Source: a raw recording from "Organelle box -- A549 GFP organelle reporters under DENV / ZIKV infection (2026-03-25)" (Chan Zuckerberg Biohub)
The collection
Live A549 human lung adenocarcinoma cells, each well carrying one GFP-tagged organelle marker, were imaged every 6 h in two uninfected wells, a Dengue-virus well and a Zika-virus well, to follow organelles and label-free cell appearance over time. Nobody chose this field for what it shows.

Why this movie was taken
It is one of 15 uninfected control fields for the ACTB marker (wells A3 and B3); this one is from well B3. Left: GFP-tagged ACTB, marking the actin cytoskeleton, as a maximum projection that may not span the cells' whole depth. Right: one plane of label-free phase reconstructed from brightfield, same field. Only 4 frames, at 0, 6, 12 and 18 h after the first frame; in the experiment, filming began a few hours after virus was added to the infected wells. Spinning-disk confocal, 0.353 µm per pixel. Fluorescence is reduced in size and shown at gamma 0.7 with fixed contrast; the brightest parts can saturate. Bleaching, drift and focus are uncorrected. Cells can move, divide or detach unseen between frames, so identities across frames may be uncertain.

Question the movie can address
Without virus, what happens over 18 h to cell number, shape, position and contacts, and to the level and distribution of the GFP signal?

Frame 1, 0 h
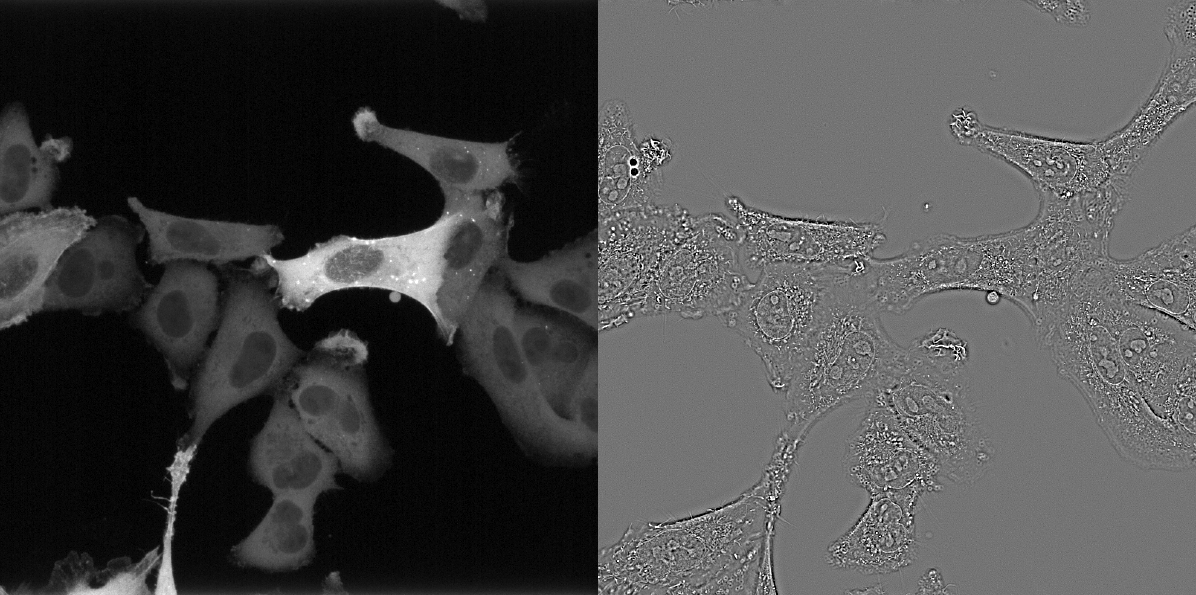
These are A549 lung carcinoma cells, an epithelial line that crawls, spreads and divides on a flat substrate. Beta-actin, the GFP-tagged protein, cycles between soluble monomers and filaments: branched networks push out lamellipodia and ruffles, while myosin-loaded filaments pull on adhesions and neighbours. This uninfected well asks how much cell number, shape, contacts and actin change over 18 h without virus.

At the start the cells are well spread and subconfluent, joined in loose chains and small islands with bare substrate to migrate or divide into. Tagged actin fills most cytoplasm diffusely, probably a mix of monomer and unresolved fine filaments, and is lower in nuclei, in keeping with the known export of actin from the nucleus by exportin-6 [PMC6694222]. It concentrates in folded ruffles at several cell ends, so polymerization there is probably active. The brightest cell has smooth concave edges between anchored corners, as expected under contractile tension, plus bright puncta of uncertain identity. Its much stronger signal than its neighbours' suggests uneven tag expression rather than proportionally more total actin. Lower down, a thin, actin-rich process, perhaps a stretched tail, reaches up to the chain along the flank of a large cell that phase shows but that carries no detectable tagged actin, so not every dark area is bare substrate. Some cells seem to hold two nuclei or one lobed nucleus, and no cell is clearly rounded for mitosis.

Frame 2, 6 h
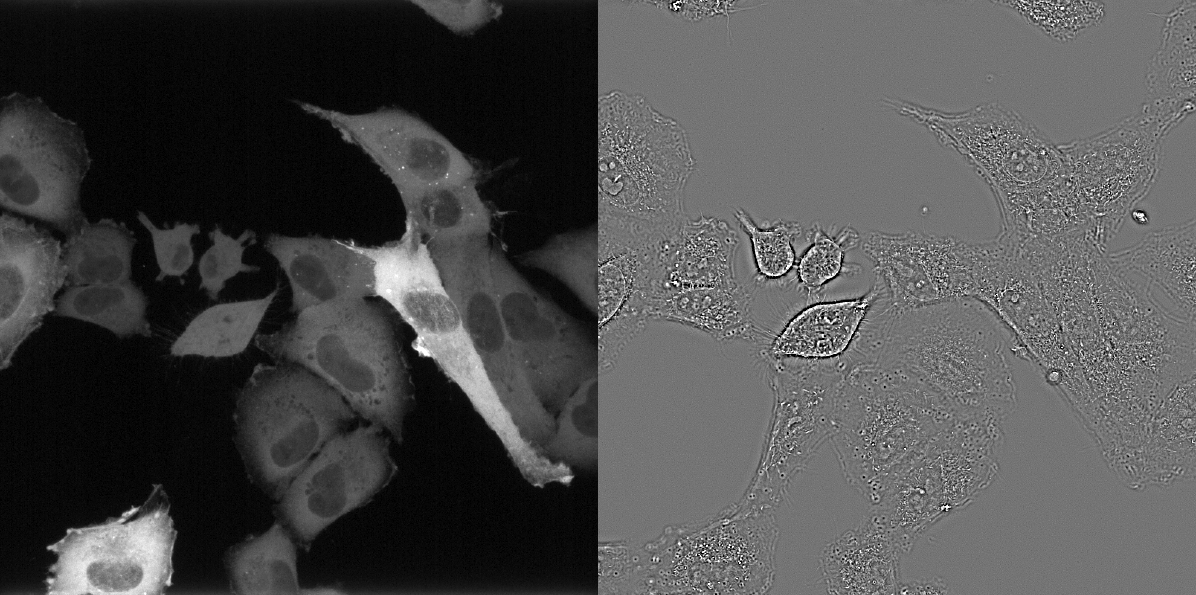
Over these 6 h the sheet rearranges by crawling and probably also by division. Two small, compact neighbours with stubby projections now sit left of centre, where one elongated cell lay, and look like daughters respreading after cytokinesis. Below them, a lens-shaped, thick-edged cell bristles with fine fibres and lacks a clear actin-poor nucleus, suggesting mitotic entry, when the nuclear envelope breaks down and adhesions retract. It shows no metaphase plate, only two small actin-poor patches about 8 µm apart, perhaps persisting nucleoli or chromosome masses. Neither division was caught, and partial detachment could look similar.

The brightest cell, if it is the same one, has turned from bridging its neighbours to lying obliquely along them, with a long arm ending in an actin-rich tip. Its signal stays high, consistent with stable differences in tag expression. The ruffled cap on the upper cell has become a tapered point roughly 28 µm farther out, while the nucleus followed by about 10 µm, so this end was protruding rather than trailing. The capped cell at the upper left has likewise spread into a broad, thin-edged lamella, so its cap was probably a folded protrusion. The lower cells have spread too. The thin process is gone, perhaps retracted into the bright, ruffle-edged cell below. A cell without detectable tagged actin still occupies part of the apparent gap left of centre.

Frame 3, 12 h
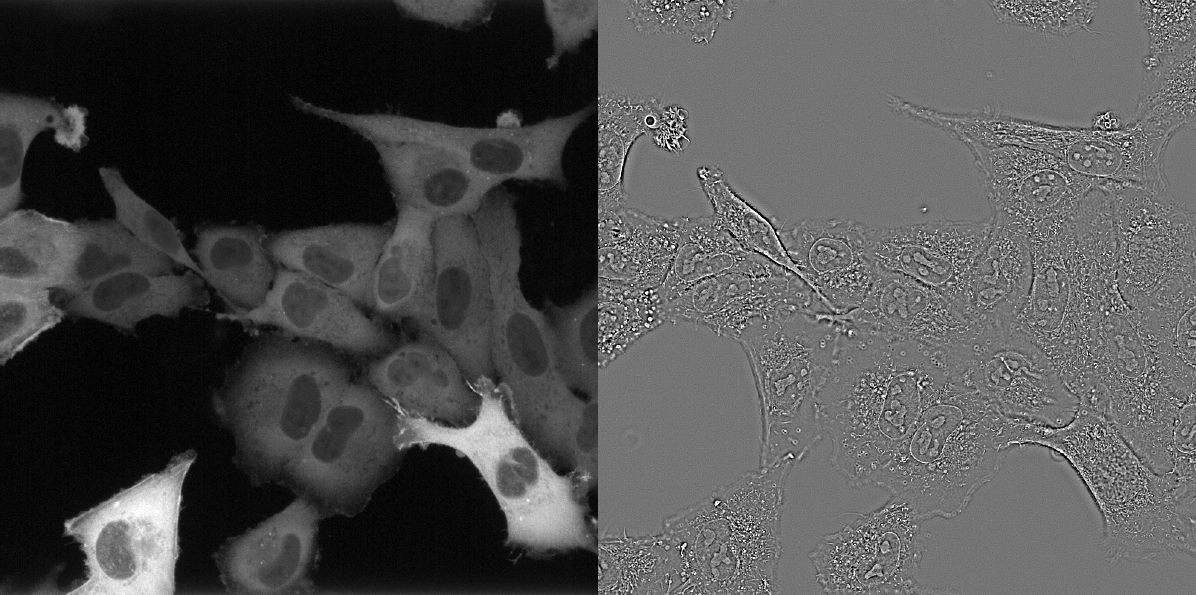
The cells keep migrating and close much of the gap through the middle of the field, forming a more continuous sheet: tagged cells now cover about 44% of the field, against 30% at the start. The strongly tagged bridging cell, recognisable by its signal, has moved its nucleus about 64 µm, several nuclear lengths, toward its earlier actin-rich tip, so that tip was probably its leading edge. Two arms now trail toward its neighbours, ending in actin-rich fibres that look like retracting, still-anchored tails. Its nucleus is deeply cleft with tagged actin in the groove, perhaps an indentation caused by cytoskeletal force.

At the left edge, two nuclei lie where a strongly tagged cell showed one large nucleus at 6 h, so it has probably divided, although a second cell could have entered. The two compact cells have probably spread into the sheet, one perhaps becoming the thin spindle cell. The lens-shaped cell is gone without an identifiable daughter pair, so its mitotic entry remains unproven; it may simply have respread. Below, a broad cytoplasm holds two nuclei without a clear boundary; two distinct neighbours stood there at 6 h, favouring closely apposed or overlapping cells over a binucleate one. Beside it, another cell has a strikingly multilobed nucleus. At the upper left, the cell that had spread by 6 h has narrowed again behind a crumpled, actin-rich knob like its 0 h cap, which favours a collapsing protrusion over attached remains of a dying cell. Diffuse actin elsewhere stays similar.

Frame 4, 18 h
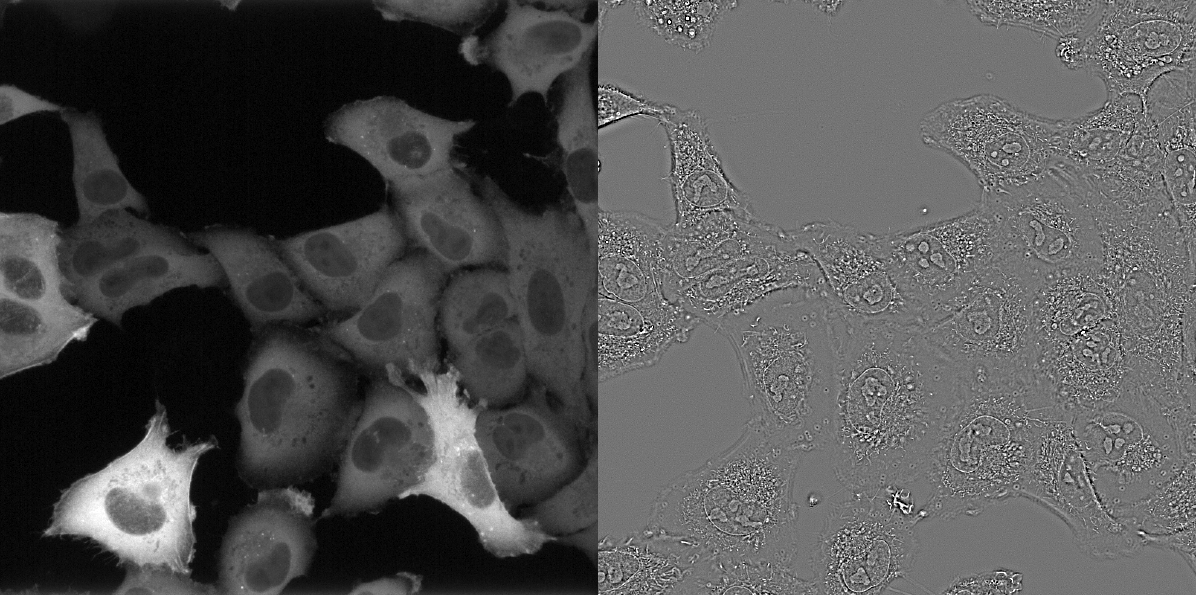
The sheet becomes more continuous, mainly as cells crawl, spread and enter from the edge: tagged cells now cover about half the field, while about the same number of tagged nuclei, 22 or 23, are visible as at 12 h. In its right half, two nuclei with a faint line between them share one rounded outline, perhaps recent daughters or a binucleate cell. Two tall cells met here at 12 h, and the neighbour with the multilobed nucleus lay close by, so the origin of this pair is unclear. The broad cytoplasm that held two nuclei now appears to have separated into cells, their nuclei about 43 µm apart and one still bilobed, favouring close apposition at 12 h, though neighbours have shuffled.

The strongly tagged bridging cell now wedges between its neighbours behind a broad, fringed, actin-rich edge where I saw trailing arms. Its nucleus has moved back about 15 µm, so the cell probably repolarised and at least one arm became protrusive, although fringes can also mark retraction. Its nucleus has lost the deep cleft and lengthened, so that indentation was probably reversible.

The long process at the upper right has withdrawn, leaving a blunt, broad edge; it had advanced by 6 h and stalled by 12 h, so it was probably a protrusion that failed or became a tail. The upper-left knob is gone, but crumpled actin-rich caps now sit on a lower cell and on one at the upper right. Tagged-actin levels stay similar and unequal between cells. Without virus, shape and contacts vary widely, with no obvious widespread death.

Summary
A549 cells couple actin assembly at protrusions to contractile pulling on adhesions and neighbours, so they can crawl, spread and rearrange while keeping some contacts. At 0 h they formed loose chains and islands, with tagged actin diffuse in the cytoplasm, lower in nuclei and concentrated in ruffles. By 6 h the islands had rearranged, two compact neighbours looked like recent daughters, and two ruffled caps had given way to extended protrusions. By 12 h cells had closed much of the central gap, a strongly tagged cell at the left edge had probably become two, and the strongly tagged bridging cell had moved about 64 µm toward its earlier actin-rich tip. By 18 h that cell was wedged between neighbours with a broad, fringed edge on the side where its arms had trailed and its nucleus had moved back about 15 µm, suggesting that its polarity reversed. Two closely apposed nuclei in a rounded outline may mark another recent division or a binucleate cell. The broad cytoplasm with two nuclei at 12 h probably became separate cells, but reshuffling leaves that match uncertain. Protrusions came and went throughout, while bright and dim cells coexisted in every frame.

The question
The movie answers this partly. Shape, position and contacts clearly change across all four frames: cells elongate, spread and retract processes, and tagged cells cover about 30% of the field at 0 h and 50% at 18 h. Visible tagged nuclei rise from about 18 to 22 or 23, with most of the rise between 6 and 12 h, but cells cross the field edges and untagged cells complicate counting. Division is plausible at 6 and 12 h and possible at 18 h, but never caught. Total GFP light rises about 1.6-fold, largely because tagged cells cover more area; typical signal within them shows no steady rise or fall. GFP remains mainly cytoplasmic, with local enrichment moving between ruffles, tips and edges. Saturation, projection and uncorrected bleaching or focus prevent firm quantification. Widespread death is not evident, and one uninfected field cannot establish a viral effect.

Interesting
1. The strongly tagged bridging cell's nucleus was deeply cleft at 12 h and smoother and longer at 18 h. Its changing shape could reflect forces from repolarising actin, though rotation could mimic this. Confidence is moderate. Imaging a nuclear-envelope marker in 3D every few minutes, with and without myosin inhibition, would test it.

2. A cell visible in phase at the lower left at 0 h, and one left of centre at 6, 12 and 18 h that may be the same cell, have tagged actin indistinguishable from background, while strongly tagged cells persist elsewhere. This could reflect untagged or silenced cells, or mixed expression. Confidence is high for the mismatch and low for its cause. Sorting bright and dim clones, genotyping them and staining total actin would distinguish these.

3. Crumpled, actin-rich caps appear on cells at 0, 12 and 18 h without virus. The upper-left cell seems to carry one at 0 h, a broad lamella at 6 h and another cap at 12 h, which favours folded or collapsing protrusions over attached cell remains. Confidence is high that they recur, moderate about their identity. Minute-scale imaging with membrane and death markers, plus Arp2/3 inhibition, would help. They could confound scoring of viral damage.

